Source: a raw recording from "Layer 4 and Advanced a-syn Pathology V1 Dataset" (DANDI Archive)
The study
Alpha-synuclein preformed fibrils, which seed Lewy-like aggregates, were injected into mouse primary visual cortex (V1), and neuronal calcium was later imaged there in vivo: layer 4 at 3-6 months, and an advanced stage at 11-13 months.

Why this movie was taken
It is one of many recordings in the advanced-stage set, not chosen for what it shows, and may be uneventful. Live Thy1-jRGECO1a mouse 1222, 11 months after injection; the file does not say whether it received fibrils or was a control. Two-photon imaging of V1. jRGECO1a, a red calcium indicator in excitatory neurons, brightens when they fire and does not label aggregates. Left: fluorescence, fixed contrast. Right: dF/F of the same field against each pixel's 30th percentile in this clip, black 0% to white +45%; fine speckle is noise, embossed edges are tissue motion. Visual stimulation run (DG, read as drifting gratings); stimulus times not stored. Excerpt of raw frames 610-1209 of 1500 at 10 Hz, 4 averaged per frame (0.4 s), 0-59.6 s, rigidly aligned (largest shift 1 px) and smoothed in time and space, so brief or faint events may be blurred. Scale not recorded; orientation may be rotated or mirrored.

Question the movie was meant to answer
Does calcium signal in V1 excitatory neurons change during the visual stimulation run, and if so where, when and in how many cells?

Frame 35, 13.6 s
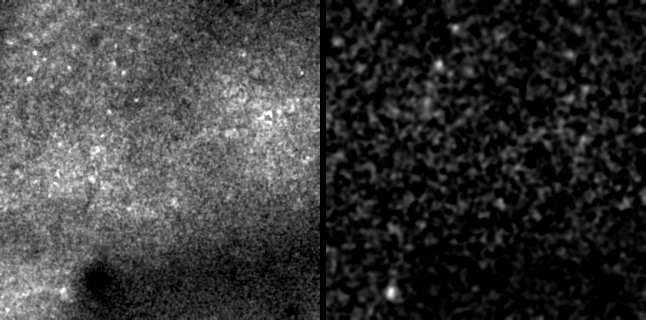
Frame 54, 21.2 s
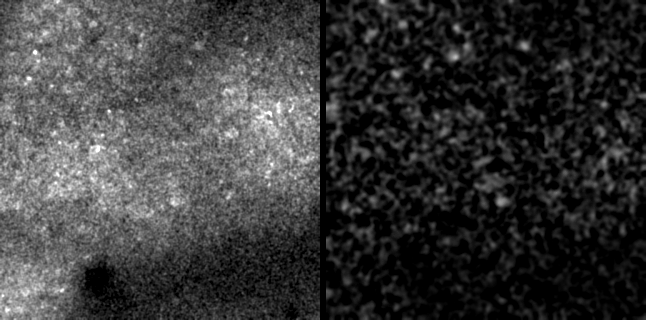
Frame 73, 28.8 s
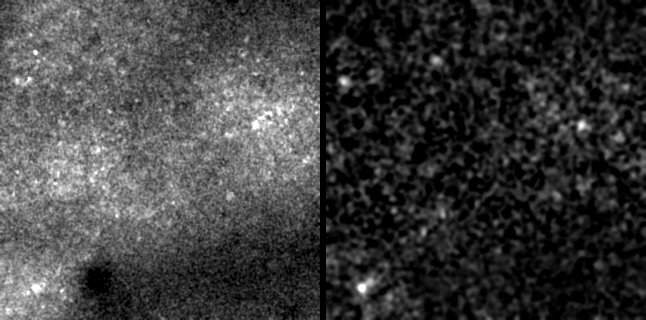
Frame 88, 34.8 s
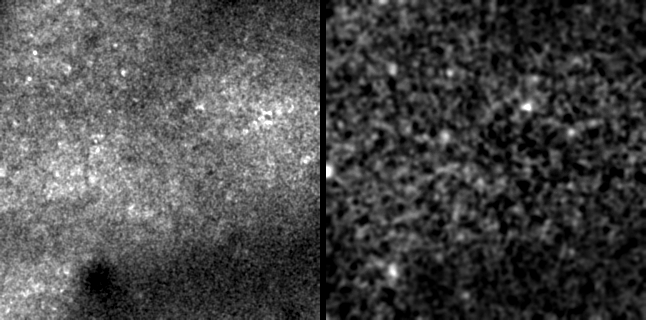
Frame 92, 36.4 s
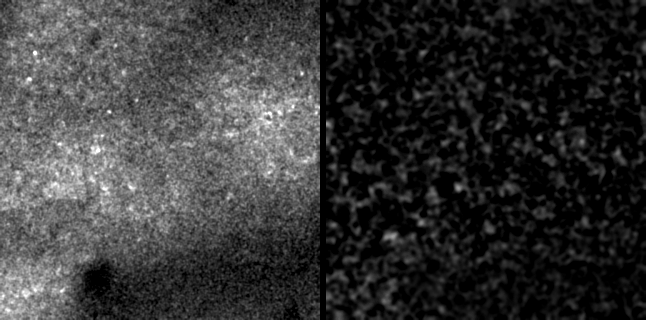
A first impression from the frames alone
Several unrelated small structures fire again about 32 s later, i.e. after eight of the 4 s beats. The frames and notes give repeats at the same places: the ring at 11.6 s (a weak rise the notes missed) and 43.6 s, and again at 20.4 and 52.4 s; the edge structure with it at 20.4 and 52.4 s; the upper punctum at 26.8-27.2 and 58.8-59.6 s; the flank punctum near 24.4 and 56.4 s; more loosely, the spot beside the vessel gap at 11.6-13.6 and 44-45 s. The deepest early neuropil trough (5.2 s) also has a partner at 37.2 s. Grating runs commonly cycle through a fixed set of directions, often eight. Eight conditions of 4 s would bring a tuned structure back after 32 s, even though the neuropil follows every 4 s. This inference would explain why different structures take turns and would be stronger evidence of visual drive than the 4 s beat. Against it: under two cycles are visible; ring flares at 37.6 and 55.6 s, the edge structure at 28.8 s and the 45.2 s trough lack clear partners; and with about 50 places some repeats will occur by chance.

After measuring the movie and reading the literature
A few visual-cortex spots re-fire 32 seconds later
In one minute of mouse visual cortex recording, 7 of 69 active spots lit up twice 32 seconds apart, more than the 2 pairs expected by chance, which may mean that a set of moving patterns was being repeated, but other recordings support this only weakly and the list of patterns shown is missing.

What cannot be tested comes first. There is no stimulus log, the clip holds 600 of 1500 raw frames, and a 32 s cycle fits less than twice. The other movies support the idea only weakly.

Small structures in mouse V1 flash during this grating run while the neuropil follows a 4 s beat that is absent from the spontaneous run. Four of five named structures fire again after 32 s. The flank punctum is clearest: 24.4 and 56.4 s, and 4.4 and 36.4 s. The ring and upper punctum also show 32 s specificity; the edge structure does not, and several flares lack partners. The vessel pair is two different places, and the trough pair is unremarkable.

Over the whole field, 7 of 69 active sites hold a 32 s pair. That is 7 pairs against 2.2 expected (p 0.003), with one each at 28 and 36 s. This probability is circular, since the idea arose here. Without the named sites it is 0.05 to 0.21, depending on cut-off.

The independent test is the other grating runs. My first null treated sites as independent and was too generous. Permuting all sites together, 0 of 4 runs is significant alone, three lean positive throughout, and the pooled p is 0.047, 0.13 or 0.009 by cut-off. None survives correction over the lags examined. The spontaneous run is no real control, because grating runs reduced to its number of sites usually miss the effect too.

A side pattern hints at a fixed order: pooled similarity is low at 16 s (p 0.004-0.02) and high at 12 s (p 0.009-0.04). An eight-step cycle should then also favour 20 s, which is positive but not significant.

Processing is an unlikely cause. The 0.4 s averaging and neighbouring-frame smoothing spread signals over about a second, and the baseline is one value per pixel for the clip. Noise sent through similar smoothing gave 0 to 3 pairs at 32 s. Excerpting is the real limit, because it leaves too few cycles, and averaging may hide brief events.

What is seen is re-firing at the same place. That gratings of preferred direction caused it is inferred, at about 0.5, with chance the main rival. Such tuning is known in this mouse line: PMC6181368 shows eight-direction gratings and tuned cells. What would be left is a possible way to rebuild a missing stimulus list. Nothing bears on alpha-synuclein, as treatment is unrecorded.

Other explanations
1. Chance, helped by hand-picked pairs: about 0.3. For: no other run is individually significant, removal of named sites leaves p 0.05-0.21, vessel and trough pairs fail. Against: main excess over neighbouring lags and the positive pooled sign.
2. Stimulus-driven structures with random order or another cycle length, 32 s partly by luck: about 0.12. The 4 s beat is real; rec_16238629 also has many pairs at 40 and 44 s (11 against 5.9 and 9 against 4.9), which an eight-step cycle alone does not need.
3. Endogenous slow rhythm or shared brain-state fluctuation: about 0.05. The spontaneous run cannot exclude it, for lack of power.
4. Motion or processing artefact: about 0.03. Shift at most 1 px in main; dips pooled p 0.54 (but main dips z 1.8); noise put through similar smoothing and selection gives 0-3 pairs at 32 s, 1 of 6 runs with any excess over 1.
5. Fibril pathology: not testable; treatment not stored.

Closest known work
PMC6181368 (opened at matching passages), nearest: Thy1-jRGECO1a mice, two-photon V1, gratings in eight directions, tuned cells with single trials and averages. Same indicator, region and probable stimulus class. Differs: known stimulus, anaesthetised mice not described as fibril-injected. What is left as new is only a weak inference of an unlogged sequence from recurrence.
PMC8643497 (opened with a search for grating, visual stim, direction; no match): cortical activity after striatal alpha-synuclein seeding; does not address this.
PMC6448874 and PMC8397766 (abstracts only): orientation tuning and stable grating responses in mouse V1.

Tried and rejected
- Population lag correlation against circular shifts: main z 1.6 at 32 s, larger at 37.2 s (3.0); null discontinuous at half the record.
- Trial vectors by peak value: lag 8 p 0.03-0.29 in main, 0.07-0.91 in other runs.
- Pixel-wise trial patterns with quadratic detrending: broad positive lags 7-10 in all six movies including spontaneous; detrending artefact.
- Drift-filtered trial vectors: filter biases the null; not used.
- Independent-site block null: overstated significance; replaced by the joint null. Low-activity sites also gave pooled z 1.9, p 0.045 at 32 s, which is unexplained.
- A check crashed; rerun as a check.
- Same-cell matching across same-mouse movies: fields do not register (r 0.08). Beat phase differs between movies, so sequences could not be aligned.
- Planted signals: main's 7 pairs correspond to roughly 10-20% periodic sites, with wide spread (0% gave 3.9, sd 1.1).

